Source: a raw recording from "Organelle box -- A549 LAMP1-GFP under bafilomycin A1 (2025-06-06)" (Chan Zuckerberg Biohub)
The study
Live, uninfected A549 human lung adenocarcinoma cells, endogenously GFP-tagged at LAMP1 (a lysosome marker), were given bafilomycin A1 (5 or 50 nM), which blocks lysosomal acidification, or the vehicle DMSO, 3 h or 20 h before the first frame. Nine fields were filmed per condition.

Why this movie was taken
It is one field of the 50 nM, 3 h condition, part of a collection comparing dose and treatment time; it was not chosen for what it shows. Top left: LAMP1-GFP. Top right: brightfield, one plane. Bottom left: nuclear stain (DAPI channel). Bottom right: merge, GFP green and nuclei magenta. Spinning-disk confocal, 0.349 µm per pixel. There are only four frames, at 3, 4.65, 5.65 and 6.65 h after treatment, so the addition itself is not filmed and cells can move, divide or detach unseen between frames. GFP is a maximum projection that may not span the whole cell depth. Fluorescence is reduced in size and shown with gamma 0.7 and fixed contrast; the brightest parts can saturate. Bleaching, drift and focus are not corrected. Fields of one well may overlap and are not independent replicates.

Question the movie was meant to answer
Do the LAMP1-GFP signal (its brightness, and the size and distribution of labelled structures), the cells and their nuclei change between 3 and 6.65 h of 50 nM bafilomycin A1, and if so how?

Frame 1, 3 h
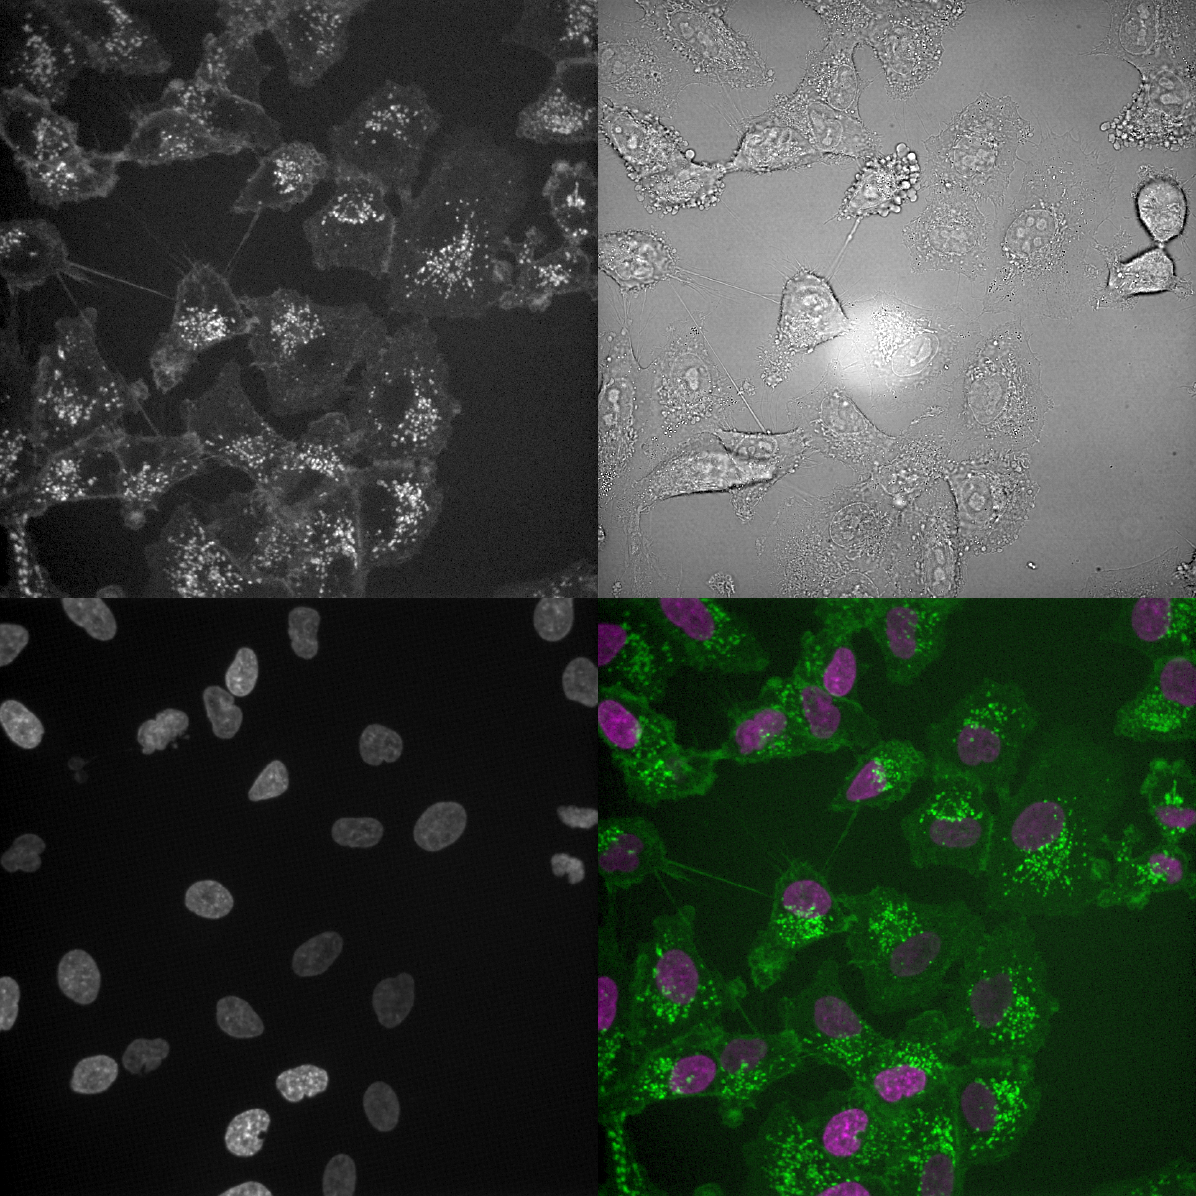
These A549 lung adenocarcinoma cells carry GFP on their own LAMP1, a glycoprotein of late endosome and lysosome membranes. The V-ATPase normally pumps protons into these organelles, allowing hydrolases to digest endocytic and autophagic cargo, while motors move them between the cell periphery and the perinuclear centre. Bafilomycin A1 binds the c-ring in the V-ATPase's membrane sector and stops pumping (PMC7979754). In other cells, the lumen then neutralises, degradation stalls and undigested compartments accumulate, sometimes swelling. LAMP1 reports the membranes, not their pH.

After 3 h of drug, the cells still hold discrete LAMP1 puncta, about 1 µm across, mostly clustered beside or around the nucleus, with fewer toward the edges. They are not obviously ballooned into large rings. Fainter LAMP1 outlines cell bodies, the thin processes linking some cells and the blebs of one cell, consistent with a plasma-membrane pool. Most cells remain spread, but several carry rounded blebs at their margins, suggesting stress in a subset. Two rounded cells joined by a narrow neck, each with a nucleus, may be daughters finishing division. Most nuclei are smooth ovals; a few are lobed, and one has small DNA-positive bodies nearby, possibly micronuclei or debris. A DMSO field at the same time also shows mostly perinuclear puncta of similar width and a few blebbed cells, so neither pattern can be assigned to bafilomycin.

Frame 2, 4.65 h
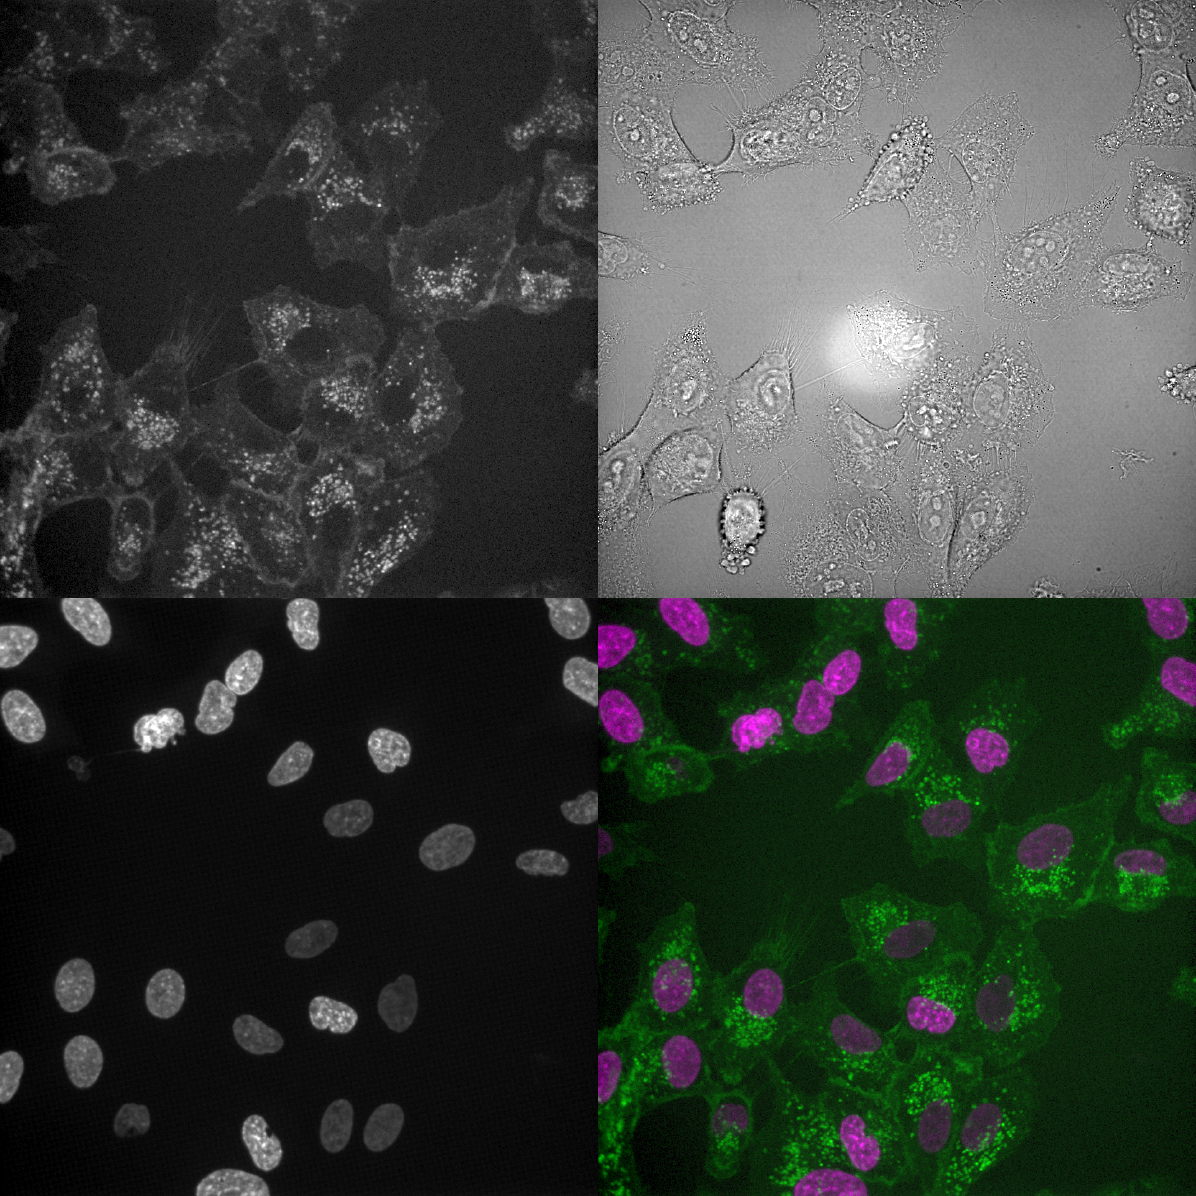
LAMP1 compartments stay discrete and mostly perinuclear, still about 1 µm across and without large rings, so the lysosomal pattern holds through this interval. LAMP1-GFP is dimmer overall, most clearly in the upper cells, where perinuclear signal falls to about two-thirds against four-fifths elsewhere. Those same cells' nuclei stain roughly twice as brightly, while most lower nuclei barely change. A DMSO field also loses about a fifth of its LAMP1 signal and gains nuclear stain over this interval, so bleaching and dye uptake explain the general trend better than LAMP1 loss; uneven light exposure could add the upper excess.

The necked pair has spread, each cell holding LAMP1 clusters, but a fine strand with a dense knot still links them, probably an intercellular bridge with its midbody. This supports late division and shows that daughters can spread under the drug before the link is cut. Another cell has migrated, trailing retraction fibres. The most blebbed cell has elongated and lost many blebs, and cells at the upper left and upper right have also lost theirs, while a different cell has rounded up with marginal blebs, so stress is individual and partly reversible.

The small DNA bodies beside the lobed nucleus now look less like debris: a fine DNA thread links some to it across a cell-cell neck, probably a chromatin bridge from faulty division, already faint at 3 h.

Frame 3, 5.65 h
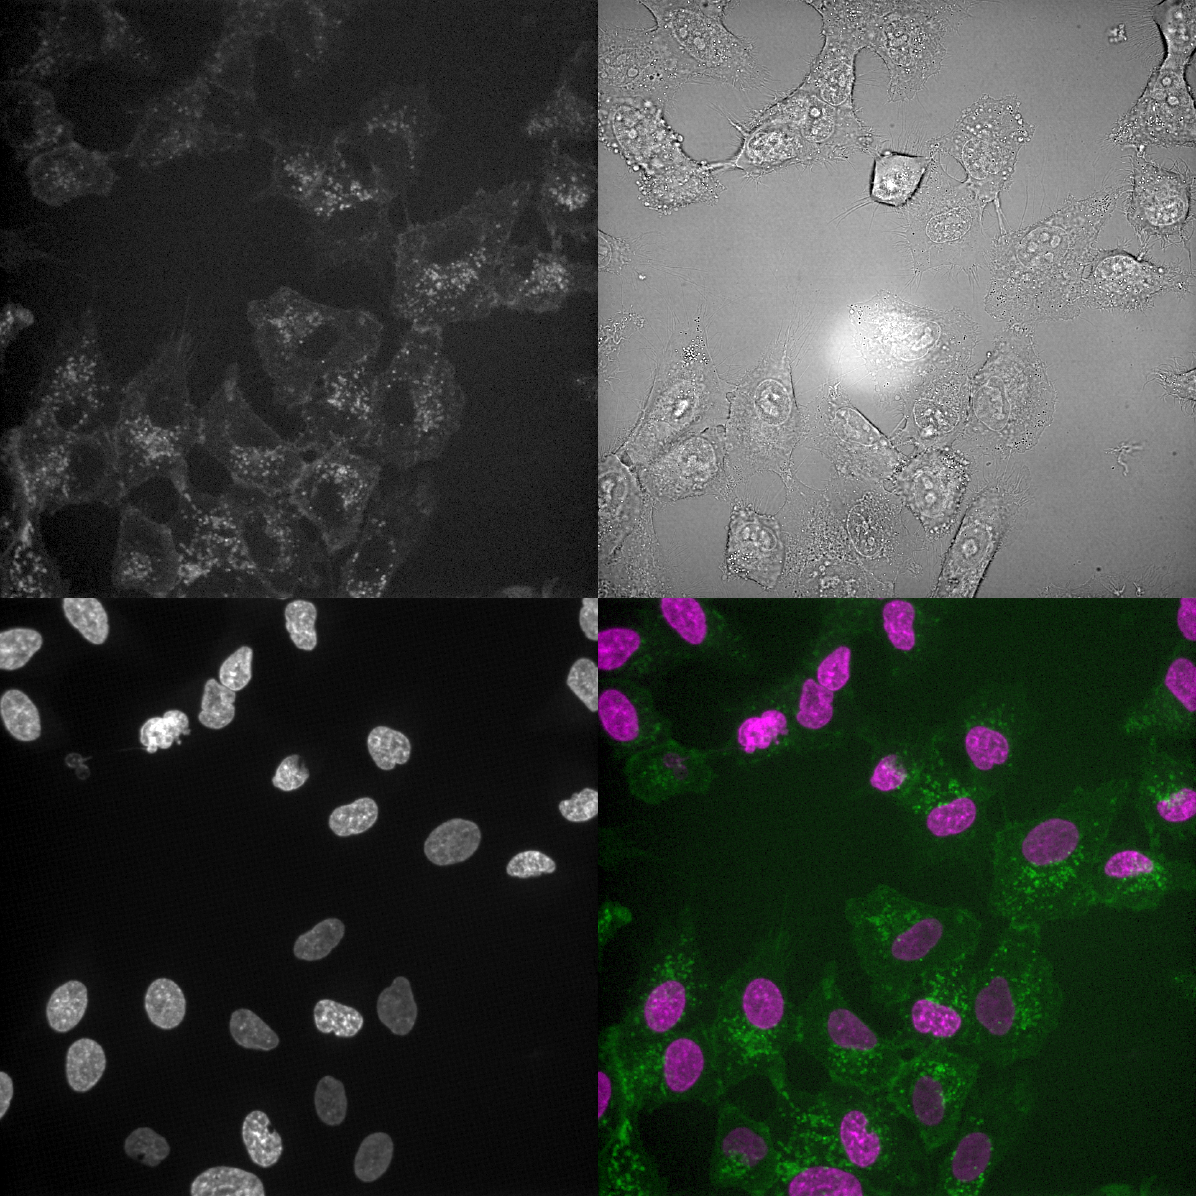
Cells keep changing shape individually while their lysosomal system stays much the same. The cell that was rounded and blebbed at 4.65 h has spread again, so that state was not early death. The elongated cell that had been losing blebs has pulled in to a compact, angular body. Its nucleus is about 15% smaller in outline and notched, with LAMP1 clusters on the notched side; contraction or crowding by organelles could both indent it. An upper-left cell has regained the marginal blebs it had lost since 3 h, consistent with shifting actomyosin tension rather than steady decline. A flat cell beside the compact one has gained small bright round bodies at its margin and over its cytoplasm. Most carry no LAMP1 signal, so they are probably blebs or other vesicles rather than swollen lysosomes.

LAMP1 puncta remain discrete and largely perinuclear, without large rings or a clear change in width. Their signal has fallen again, now clearly in lower cells too, along with the diffuse surface signal; a DMSO field fades likewise, which favours bleaching over lysosome loss. About half the nuclei brighten in this hour, mainly those across the middle of the field, while the upper ones, already bright, hold steady. DMSO nuclei also brighten to a similar level, so continued dye uptake, or weaker dye export, is likelier than a drug effect on chromatin.

The division bridge between the spread pair persists, and so does the DNA thread. The cell at the thread's far end shows only the small DNA bodies, suggesting severely unequal chromosome segregation, yet it retains LAMP1 puncta.

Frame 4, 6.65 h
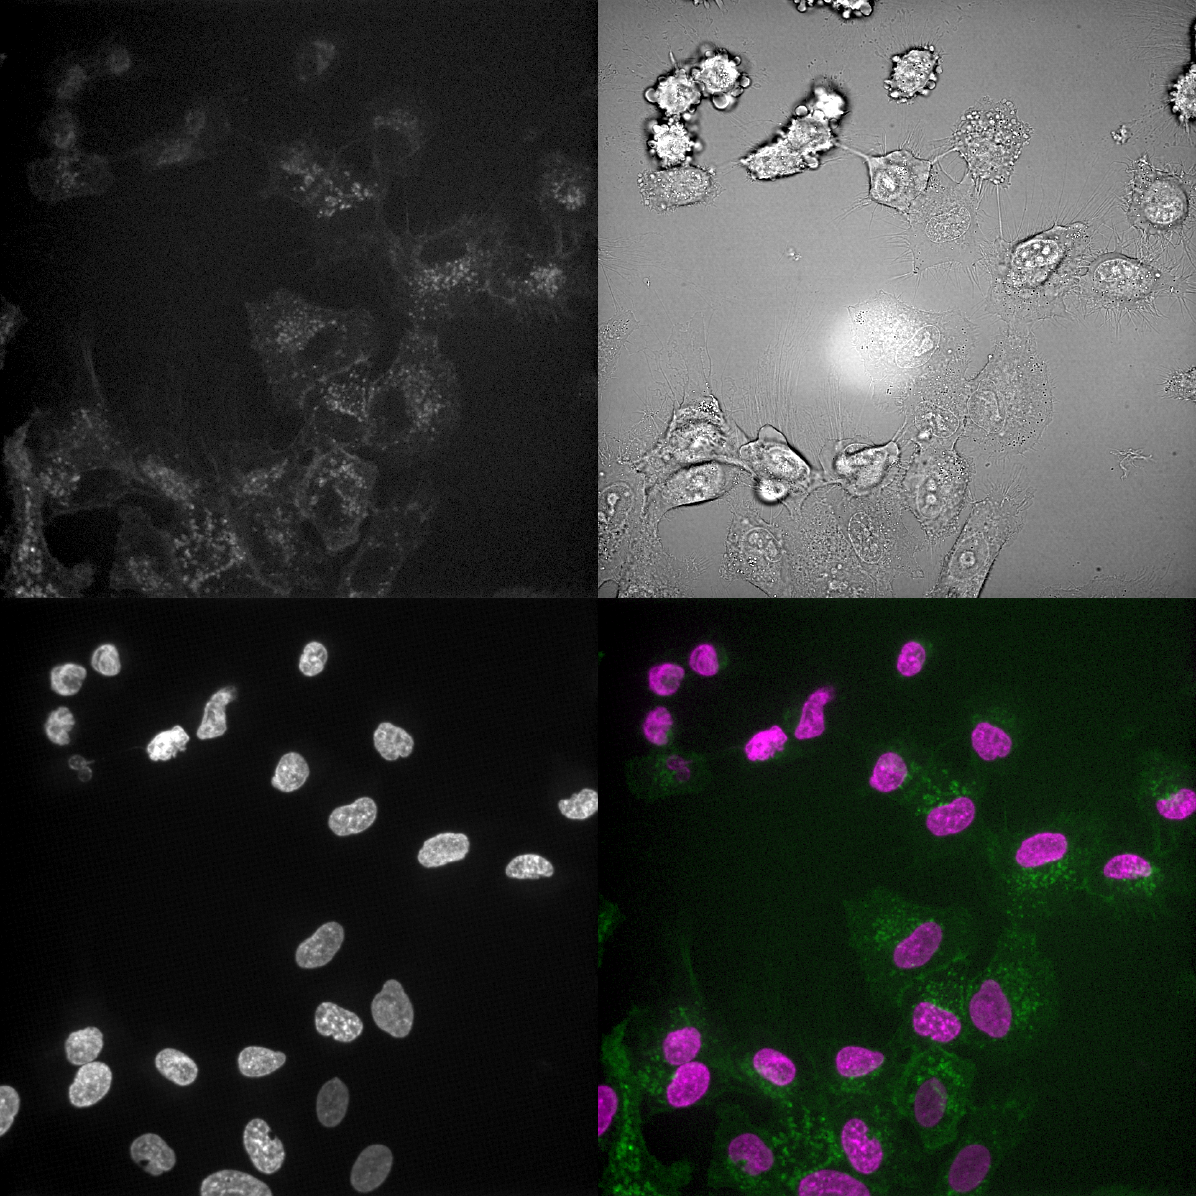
Many cells have lost adhesion and contracted within this hour, the largest change so far. In the upper group, several spread cells have become rounded and heavily blebbed, and at least one of them already had blebs at 5.65 h. That weakens the earlier reading of merely shifting tension. Strong actomyosin contraction probably pulls them in, and their nuclei are wrinkled and about 20-40% smaller in outline, as if the envelope buckled. Their stain does not brighten and none has clearly fragmented, so apoptosis is possible but unproven.

Lower-left cells have drawn together, leaving long retraction fibres, and most of their nuclei now stain more brightly. A broad cell right of centre has also pulled in, while several central cells stay flat. The compact angular cell has partly re-spread and its nucleus has lost its notch although LAMP1 clusters still lie against it, favouring reversible squeezing over crowding by organelles. The cell with only small DNA bodies also remains attached.

LAMP1 puncta persist in flat cells without large rings. The signal is dimmer and blurred in rounded cells, where height and focus confound lysosome loss. The contraction does not need bafilomycin: in one DMSO field, treated for longer, a whole region of cells rounded and blebbed in the same way after its LAMP1-GFP had dimmed strongly, whereas two other 50 nM fields of this well, and the 3 h DMSO field, stayed mostly spread. Cumulative light and dye damage is therefore the likelier driver, though an added drug effect is not excluded.

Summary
A549 cells digest cargo in late endosomes and lysosomes that the V-ATPase acidifies and motors position. Bafilomycin A1 stops the pump. LAMP1-GFP marks these membranes, not their pH or degradative activity.

At 3 h, LAMP1 compartments were discrete and mostly perinuclear, and some cells already had blebs. By 4.65 h, a necked pair, probably late in division, had spread while still joined by a fine bridge that persisted at 5.65 h, and other cells had migrated or changed shape. One cell that was rounded and blebbed at 4.65 h had spread again by 5.65 h, so early blebbing could reverse. LAMP1 compartments kept their broad arrangement while their signal fell from frame to frame, first in the upper cells. Nuclei brightened first in the upper cells, then across the middle, then at the lower left.

Between 5.65 and 6.65 h, many upper cells contracted into rounded, blebbed bodies with small, wrinkled nuclei. Some lower-left cells pulled in, leaving retraction fibres, while several central cells stayed flat with LAMP1 puncta. No nucleus clearly fragmented, so death is not shown.

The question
Partly: the signals and cells change, but no change specific to bafilomycin is seen. The contrast of the brightest LAMP1-GFP puncta falls to about a third of its 3 h value, and to roughly two-fifths in a matched DMSO field, so most of the fall fits bleaching rather than lysosome loss. Puncta stay about 1 µm wide, as in DMSO, largely perinuclear and without large rings; this is near the resolution limit, so modest swelling could be missed. Nuclear stain roughly doubles here and in DMSO. Cells change individually until 5.65 h, then many contract by 6.65 h, with nuclei 20-40% smaller in outline. A DMSO field treated for longer shows the same contraction, while other 50 nM fields of this well and the matched DMSO field mostly do not, so it does not require the drug. There is no pre-drug frame, only a few fields were compared, and fields of one well are not independent, so a small drug effect is not excluded.

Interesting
1. Contraction follows a regional warning. Here the upper cells lost most LAMP1-GFP and gained most nuclear stain by 4.65 h, and across the field the nuclei that brightened most then later shrank most. In a DMSO field, the region that dimmed most also rounded up, a frame earlier. Extra light from overlapping fields, acting on dye-loaded cells, could bleach GFP and injure both. Confidence is moderate that light and dye drive this, low that overlap is the source. Test by mapping field overlap and varying light dose, with and without dye, in DMSO and drug.

2. A DNA thread links a lobed nucleus to a neighbour showing only small DNA bodies, probably a chromatin bridge after failed segregation. By 5.65 h that neighbour's LAMP1-GFP had dimmed about as much as in nearby cells, suggesting similar exposure, yet it stayed attached while they rounded up. Little nuclear DNA may mean less dye-sensitised damage. The bridge is fairly likely; the protection idea rests on one cell. Test with lamin and membrane markers, z-stacks and more DNA-poor cells.

3. Nuclei brighten cell by cell toward a similar level, in vehicle as well as drug. Besides slow uptake, cells may stop exporting the dye: ABCG2 expels Hoechst from a subset of drug-resistant A549 cells (PMC3756282). The dye here is unnamed, so confidence is low. Test with an ABCG2 inhibitor and by adding the dye earlier.

4. One nucleus notched beside LAMP1 clusters at 5.65 h and was smooth by 6.65 h with the clusters still there, favouring actomyosin squeezing over organelle crowding. Confidence is low. Test with fast 3D imaging and myosin inhibition.

